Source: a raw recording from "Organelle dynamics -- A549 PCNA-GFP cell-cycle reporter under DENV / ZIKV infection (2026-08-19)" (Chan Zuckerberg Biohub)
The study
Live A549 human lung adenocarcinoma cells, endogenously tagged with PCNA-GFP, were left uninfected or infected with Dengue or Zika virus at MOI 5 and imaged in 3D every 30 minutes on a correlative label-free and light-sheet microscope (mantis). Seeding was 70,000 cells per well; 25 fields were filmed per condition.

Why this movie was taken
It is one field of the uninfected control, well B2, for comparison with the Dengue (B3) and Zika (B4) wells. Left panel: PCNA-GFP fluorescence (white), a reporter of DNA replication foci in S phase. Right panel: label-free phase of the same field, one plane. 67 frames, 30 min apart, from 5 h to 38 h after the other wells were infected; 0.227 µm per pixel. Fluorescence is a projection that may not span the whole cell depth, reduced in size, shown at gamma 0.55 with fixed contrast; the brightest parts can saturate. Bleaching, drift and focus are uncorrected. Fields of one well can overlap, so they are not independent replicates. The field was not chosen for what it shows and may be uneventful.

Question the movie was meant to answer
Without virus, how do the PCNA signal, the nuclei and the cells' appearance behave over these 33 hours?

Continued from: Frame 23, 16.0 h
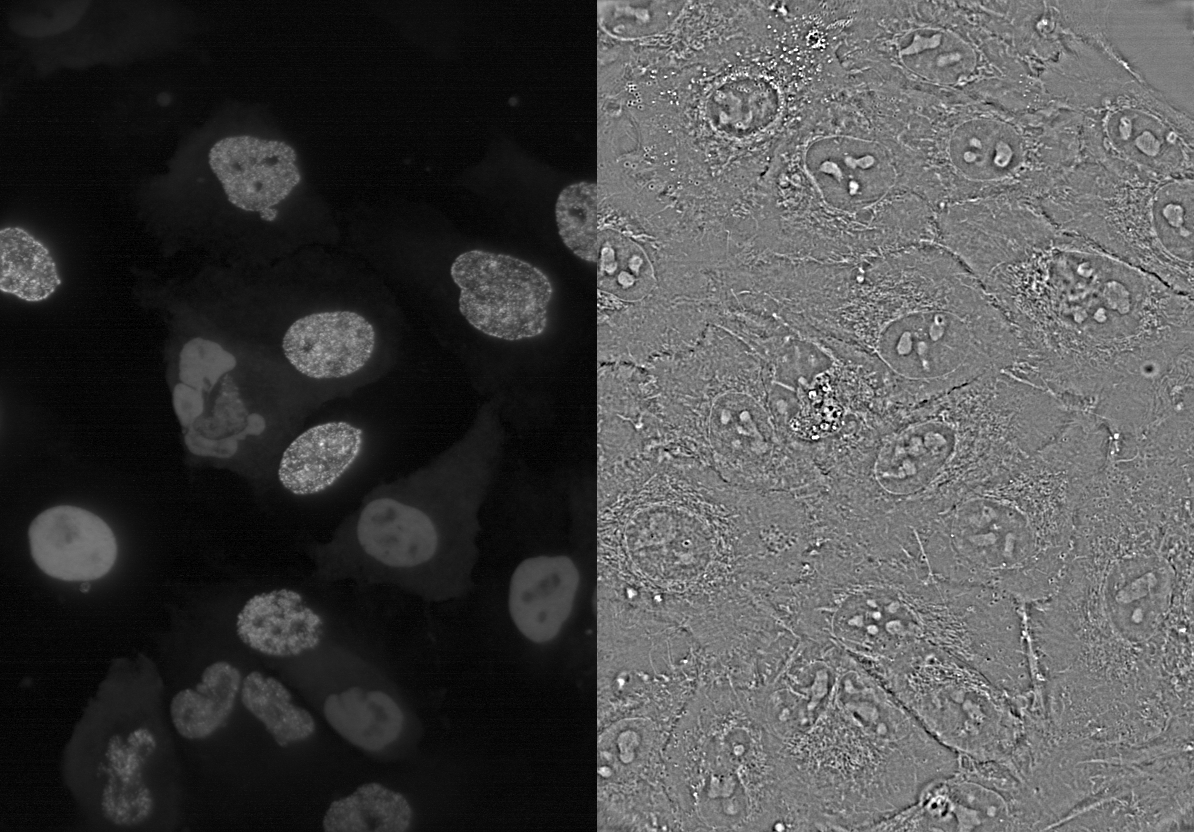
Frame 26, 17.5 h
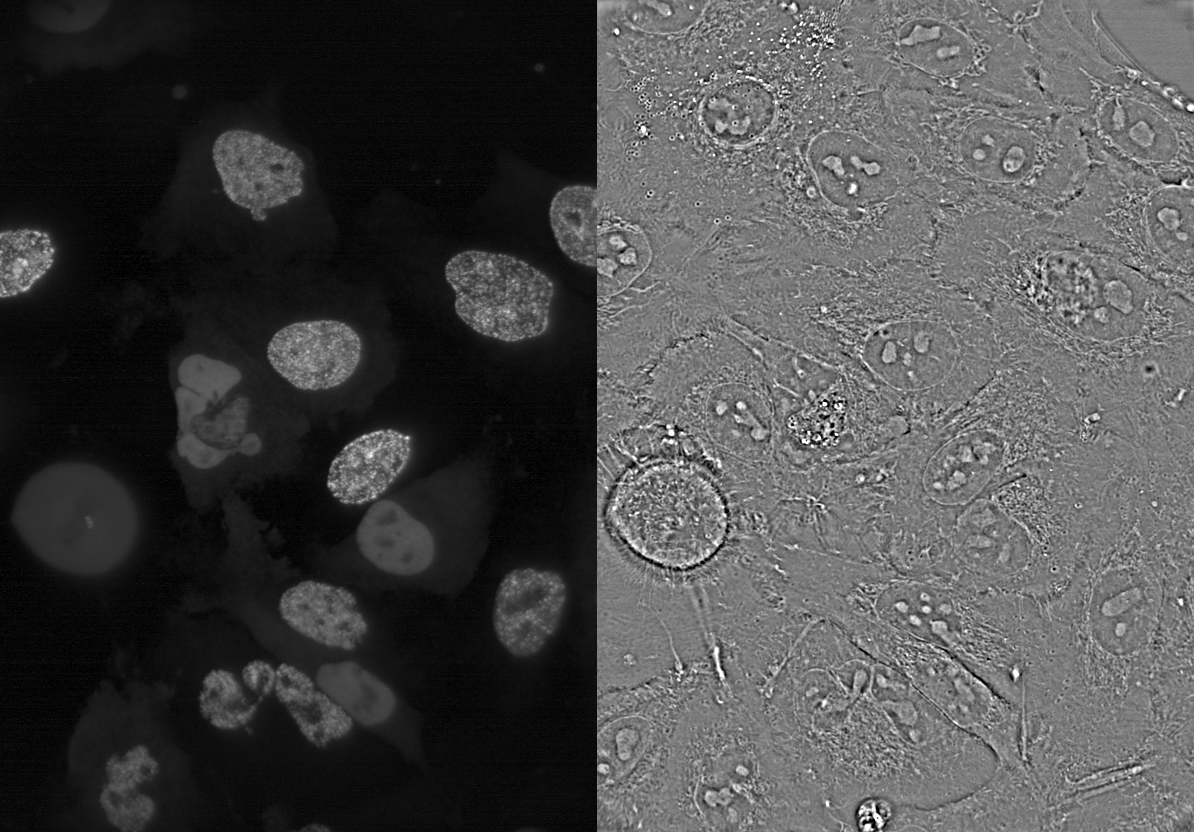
The G2 cell at the left edge enters mitosis, confirming the suspected prophase. Its nucleolar hole keeps fading through 16.5 h. By 17.0 h PCNA has spread evenly through the cell, so the nuclear envelope has broken down while the cell is still angular and pulling in its margins. By 17.5 h it is a sphere held by retraction fibres, so here rounding finishes after envelope breakdown. No dark chromosome plate is visible yet, which would fit prometaphase. G2 lasted about 4.5 to 5 h, far longer than in the indented cell. One small PCNA-rich body survives in the mitotic cytoplasm. It may be the tiny bleb or micronucleus seen beside the nucleus earlier, with PCNA trapped inside, but an aggregate is possible.

At the lower right, a nucleus still smooth at 17.0 h is patchy with foci by 17.5 h, entering S phase. It belongs to the pair that was leaving mitosis at 5 h, so its G1 took at least 12 h, against about 4 h for the fastest nuclei here. The adjoining lobed nuclei keep replicating together, their foci becoming more distinct, while the central oval nucleus brightens at its rim and in internal clusters, supporting mid S.

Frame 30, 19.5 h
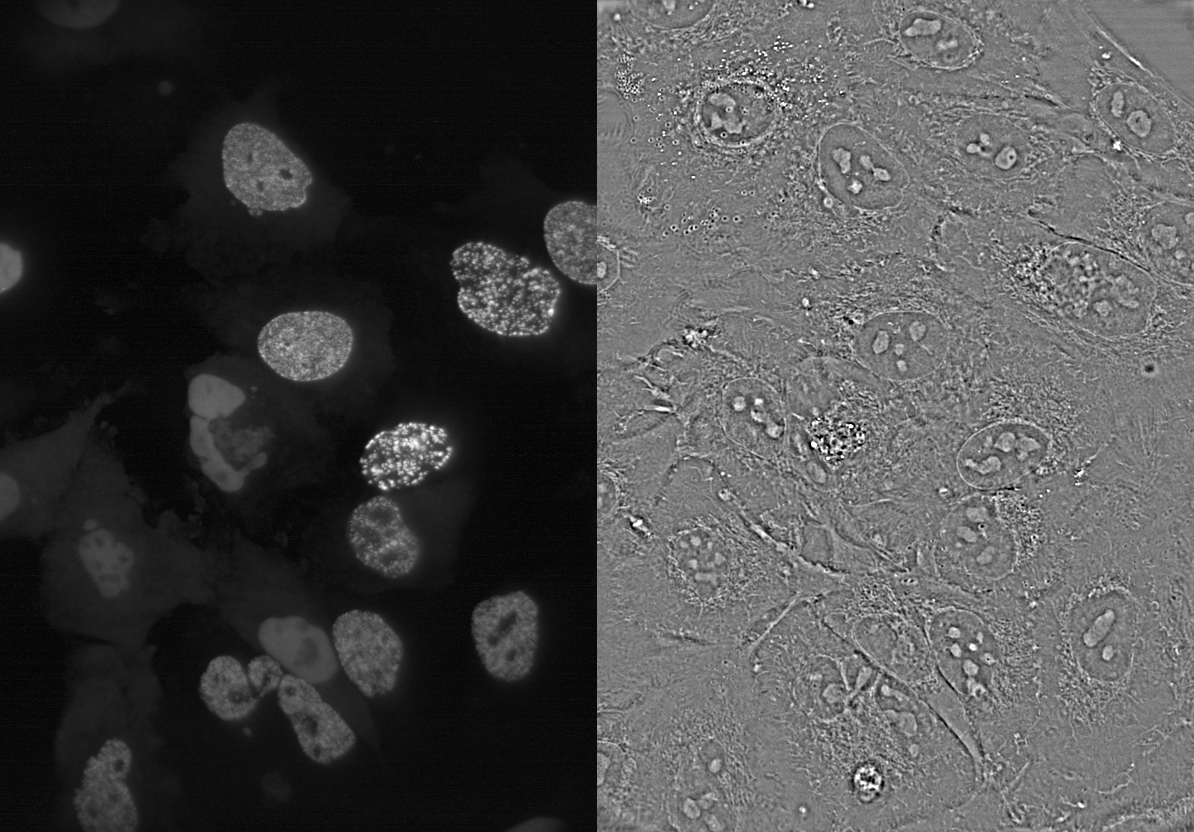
The mitotic cell at the left completes division and its daughters rebuild import-competent nuclei. By 18.0 h two blebbing cells are pulling apart with PCNA still cell-wide, about 1 to 1.5 h after envelope breakdown. By 18.5 h PCNA marks faint nuclei, and over the next hour the fully visible daughter's lobed nucleus gains contrast against the cytoplasm, with nucleolar holes: early G1. A small rounded PCNA body beside it is probably a micronucleus. A faint body in the same daughter at 18.0 h makes it plausible that this is the one carried through mitosis, but a single frame links them.

The remaining left-edge nucleus finishes S phase. Its foci become fewer and larger by 19.0 h, then its visible part is smooth at 19.5 h. It can be followed back to the upper left nucleus already replicating at 5 h, so its S phase lasted at least 14 h.

The nucleus beneath the central oval one enters S phase: smooth at 18.5 h, faintly granular at 19.0 h, full of foci by 19.5 h. It is a daughter of the indented cell's division, which gives a G1 of about 9 h. The oval and upper right nuclei gather PCNA into brighter, discrete clusters, consistent with progress toward late S.

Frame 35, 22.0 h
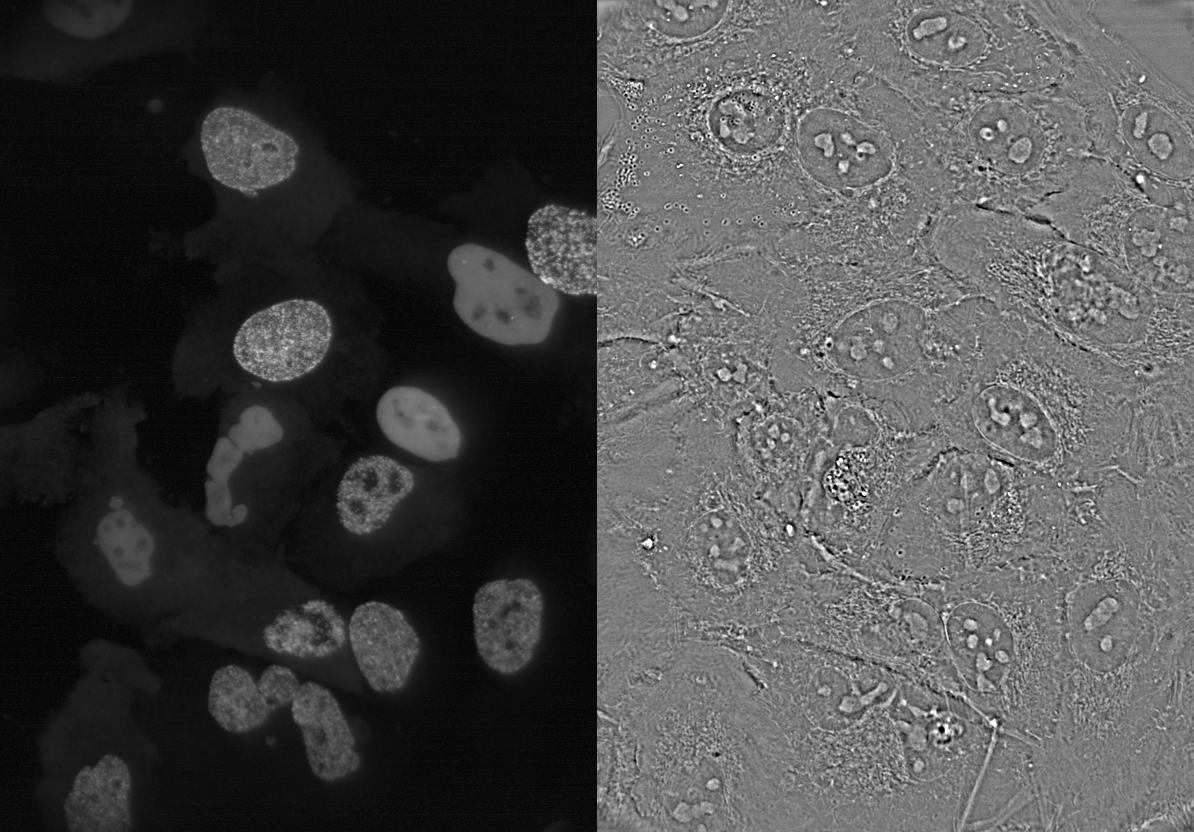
Two nuclei finish replicating their genomes and enter G2. In the central oval nucleus, PCNA falls from many clusters to fewer, large foci by 20.0 h and is nearly uniform by 20.5 h. The upper right nucleus follows: well-separated spots at 20.5 h, a few dots at 21.0 h and an almost smooth nucleoplasm by 21.5 h. It began S at 6.0 h, so its whole S phase took about 15.5 h. Late-replicating domains dwindle gradually and most clamps then leave within half an hour to an hour, though a few weak dots, some beside nucleoli, linger until about 21.5 h in the first and 22.0 h in the second.

The lower-central smooth nucleus moves the opposite way, faintly patchy at 20.5 h and full of foci by 21.0 h: it has entered S phase, 1.5 h after its sister beneath the oval nucleus and about 10.5 h after their shared division. In that sister, foci increasingly outline nucleolar holes.

An apparently untagged cell loses nucleolar contrast by 20.5 h, rounds on retraction fibres by 21.0 h and has respread by 21.5 h. Two nuclei with nucleoli lie there by 22.0 h, probably its daughters, another division invisible to PCNA.

The multinucleate cell still shows no replication foci, but its PCNA-rich bodies have closed up into a curved nucleus with one rounded companion.

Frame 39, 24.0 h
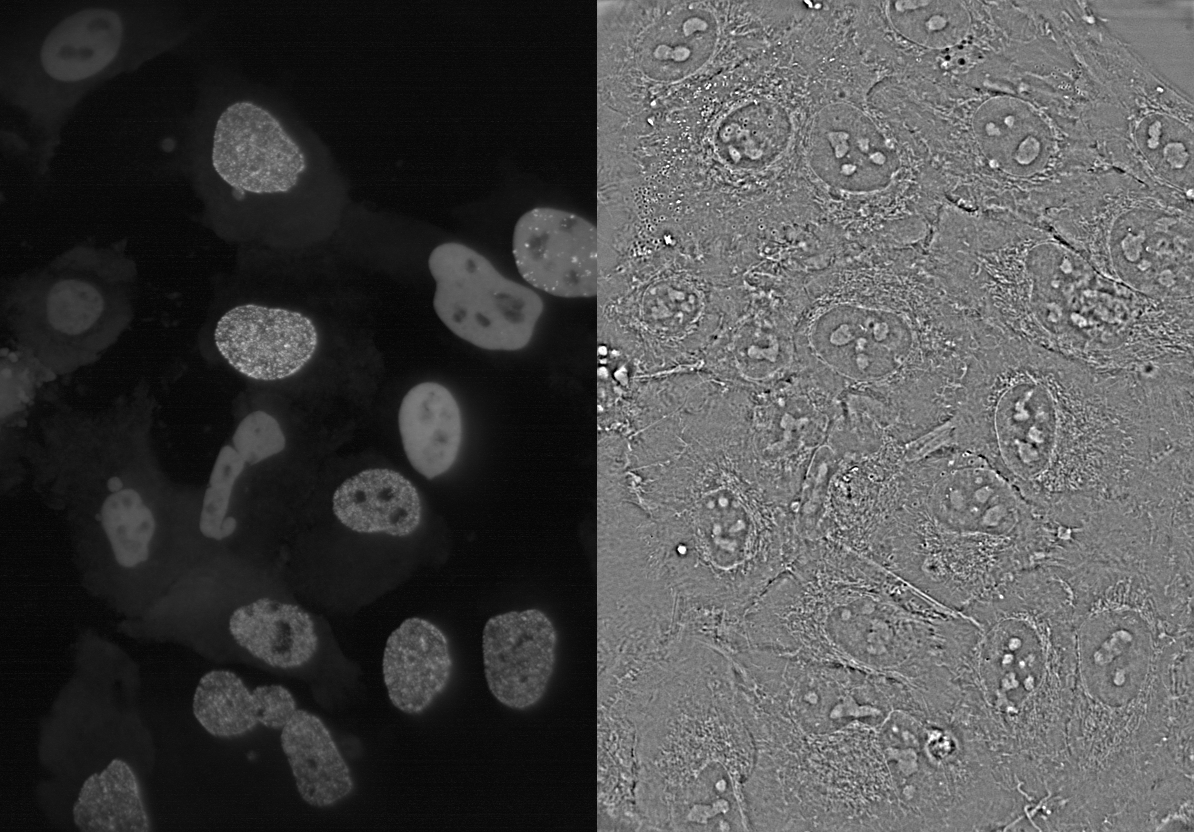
The nucleus at the right edge nears the end of S phase. Its PCNA foci become fewer, larger and brighter through 23.5 h, then by 24.0 h only small dots remain in a nearly smooth nucleoplasm. Most clamps have left the last heterochromatin domains within about half an hour, repeating the fast endgame seen earlier. It was already replicating when it came into view at 9 h, so its S phase lasted at least 15 h.

The two cells that finished S phase before it, the central oval and upper right, remain nearly smooth with intact nucleolar holes. About 3.5 and 2.5 h have passed since most of their clamps left, with no sign of prophase.

At the left edge, a cell with ragged margins and nearly cell-wide PCNA spreads into view at 23.0 h. Its dim nucleus stands out by 23.5 h and shows nucleoli in phase by 24.0 h, while a second rough GFP-containing cell appears beside it. They could be new daughters importing PCNA, but no division was seen and migration into the field is equally possible.

The uppermost and central nuclei still carry many fine foci, about 13.5 and 16.5 h after they entered S, so they replicate more slowly than their neighbours. The multinucleate cell still lacks foci, though its vesicles are dispersing.

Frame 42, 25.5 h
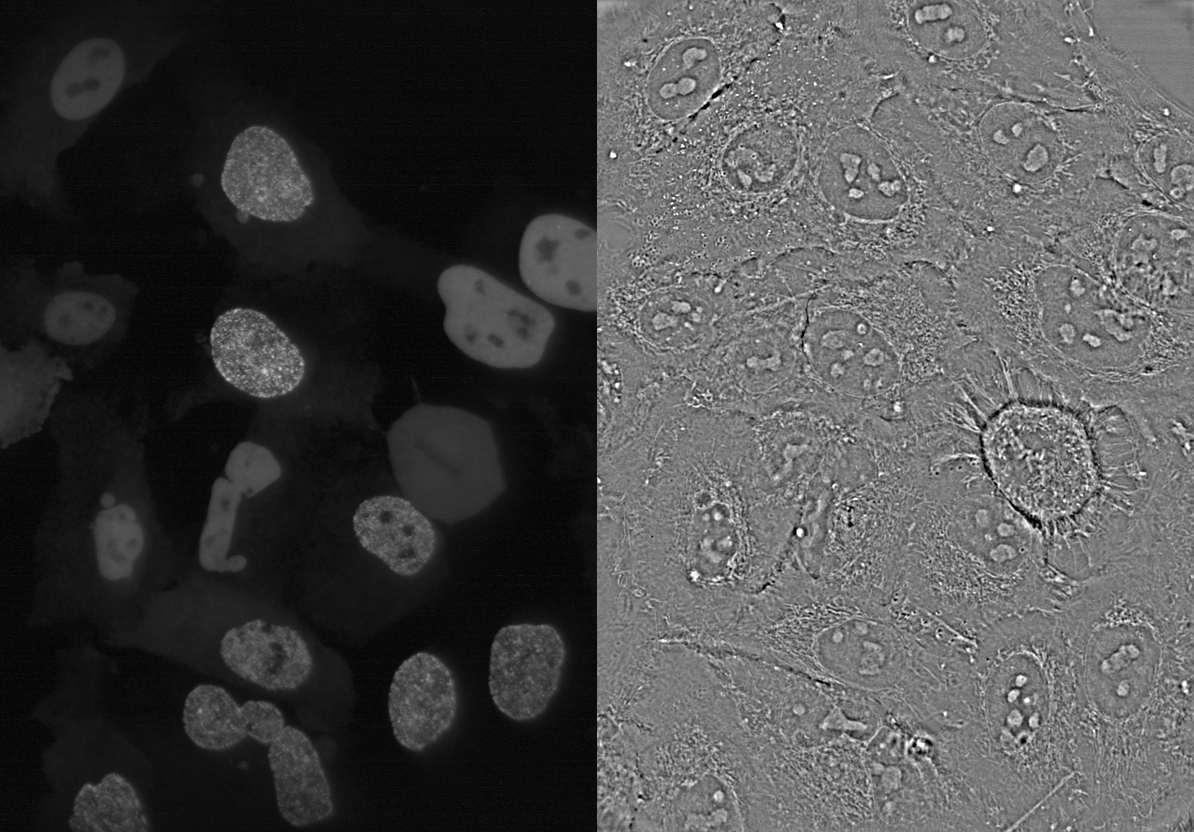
The central oval cell leaves G2 and enters mitosis. At 25.0 h its nucleus is still bounded and full of PCNA, but the nucleolar holes have blurred and its nucleoli have lost phase contrast, consistent with prophase nucleolar disassembly. By 25.5 h the envelope has broken down: PCNA is diluted through a rounding, still angular cell held by retraction fibres. A thin dark bar across it is probably the chromosome plate seen edge-on, so envelope breakdown and chromosome alignment apparently took half an hour or less. G2 lasted about 4.5 to 5 h from the loss of most foci, or about 4 h from the last weak dots, closer to the left-edge cell than to the short G2 of the indented one.

The right-edge nucleus loses its last replication dots by 24.5 h and enters G2. Its upper right neighbour keeps sharp nucleolar holes about 4 h after most of its clamps left, with no prophase yet.

At the left edge, the dim nucleus sharpens around nucleolar holes without foci, consistent with G1. The other replicating nuclei keep their foci, and the multinucleate cell still lacks them.

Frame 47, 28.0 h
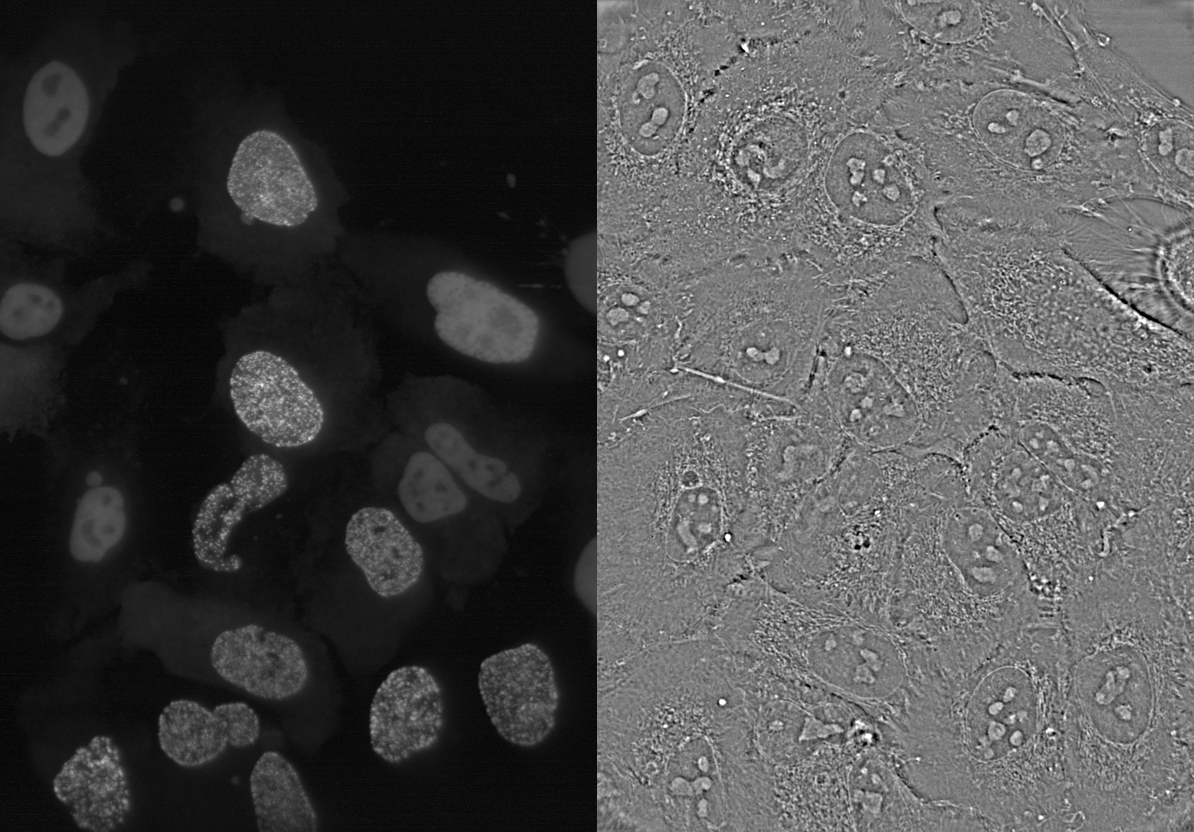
The abnormal multinucleate cell enters S phase. A few faint foci appear in its curved nucleus at 27.0 h, both it and the rounded companion body are speckled at 27.5 h, and both fill with PCNA foci by 28.0 h. Such synchrony fits connected lobes, or separate nuclei sharing S-phase activators through one cytoplasm, as in classic cell-fusion work.

The central oval cell completes division. By 26.0 h, half an hour after its plate was visible, two ragged, blebbing daughters already show faint PCNA-enriched nuclei. These sharpen and regain nucleolar holes as the cells respread, consistent with envelope rebuilding, import and early G1; one nucleus is elongated and lobed.

The upper right G2 nucleus probably reaches prophase: its sharp nucleolar holes blur and its phase nucleoli fade at 28.0 h, about 6.5 h after most of its clamps left. Its right-edge neighbour rounds up with diluted PCNA after roughly 3.5 h, suggesting envelope breakdown, although most of it lies outside the field. The bottom-left nucleus gathers larger, brighter clusters, progressing through S.

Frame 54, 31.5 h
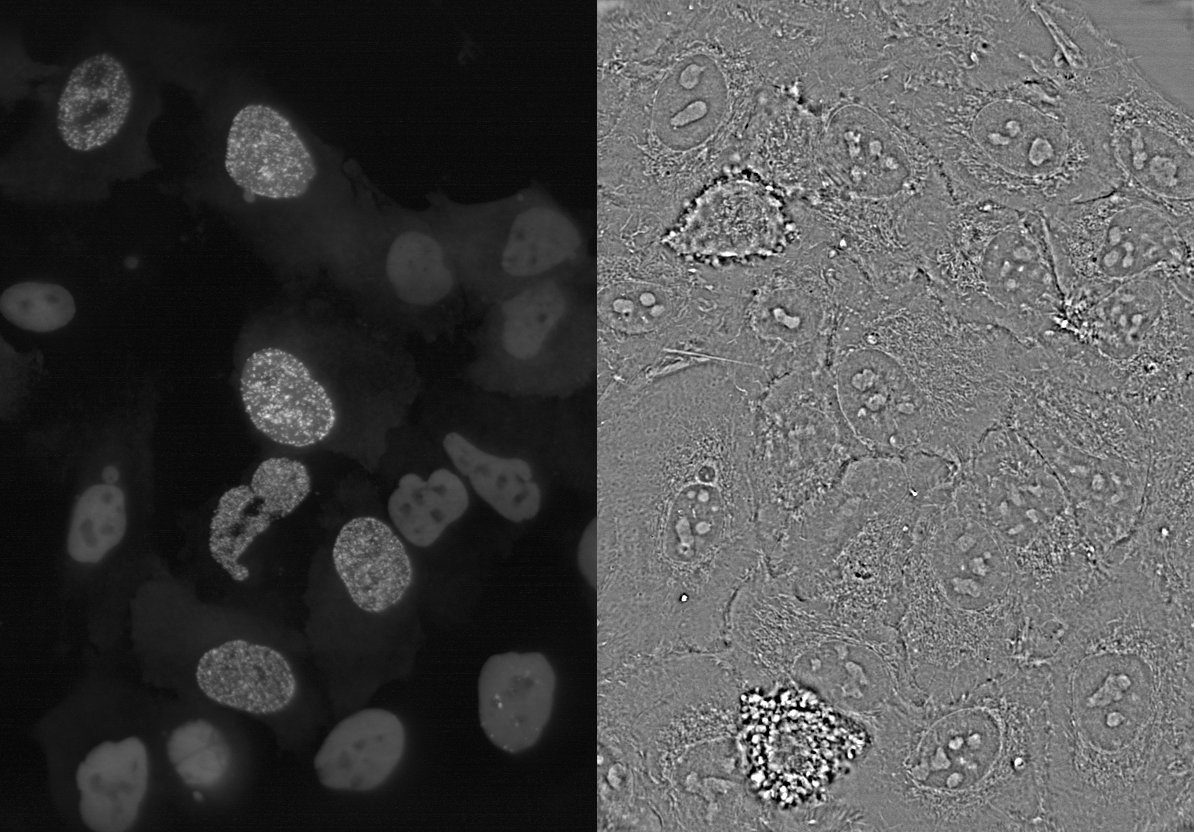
A replicating cell at the bottom probably dies. The adjoining bilobed and elongated nuclei that began S together carry foci until 30.5 h; by 31.0 h the foci are gone in both and one violently blebbing outline encloses them, so they very probably shared a binucleate cell after a cytokinesis failure. By 31.5 h the nuclei have drawn into a compact, blurred PCNA-rich mass. Retained nuclear PCNA and the lack of a chromosome plate favour apoptosis over mitosis, though the outcome is unfinished.

Elsewhere the cycle continues. The upper right cell confirms its prophase: at 28.5 h it is a PCNA-filled sphere with a thin plate, at 29.0 h it has divided, and by 30.0 h its daughters import PCNA into nuclei. Its right-edge neighbour also exits mitosis. An apparently untagged cell rounds at 30.5 h and divides by 31.0 h.

Three lower nuclei shed their late-S clusters: the bottom-left is smooth by 30.0 h, the next by 31.0 h, and the rightmost keeps only a few dots at 31.5 h. All three were followed from their first foci, giving S phases of about 14, 16.5 and 14 h. The upper left nucleus, smooth at 31.0 h, then fills with foci, entering S phase.

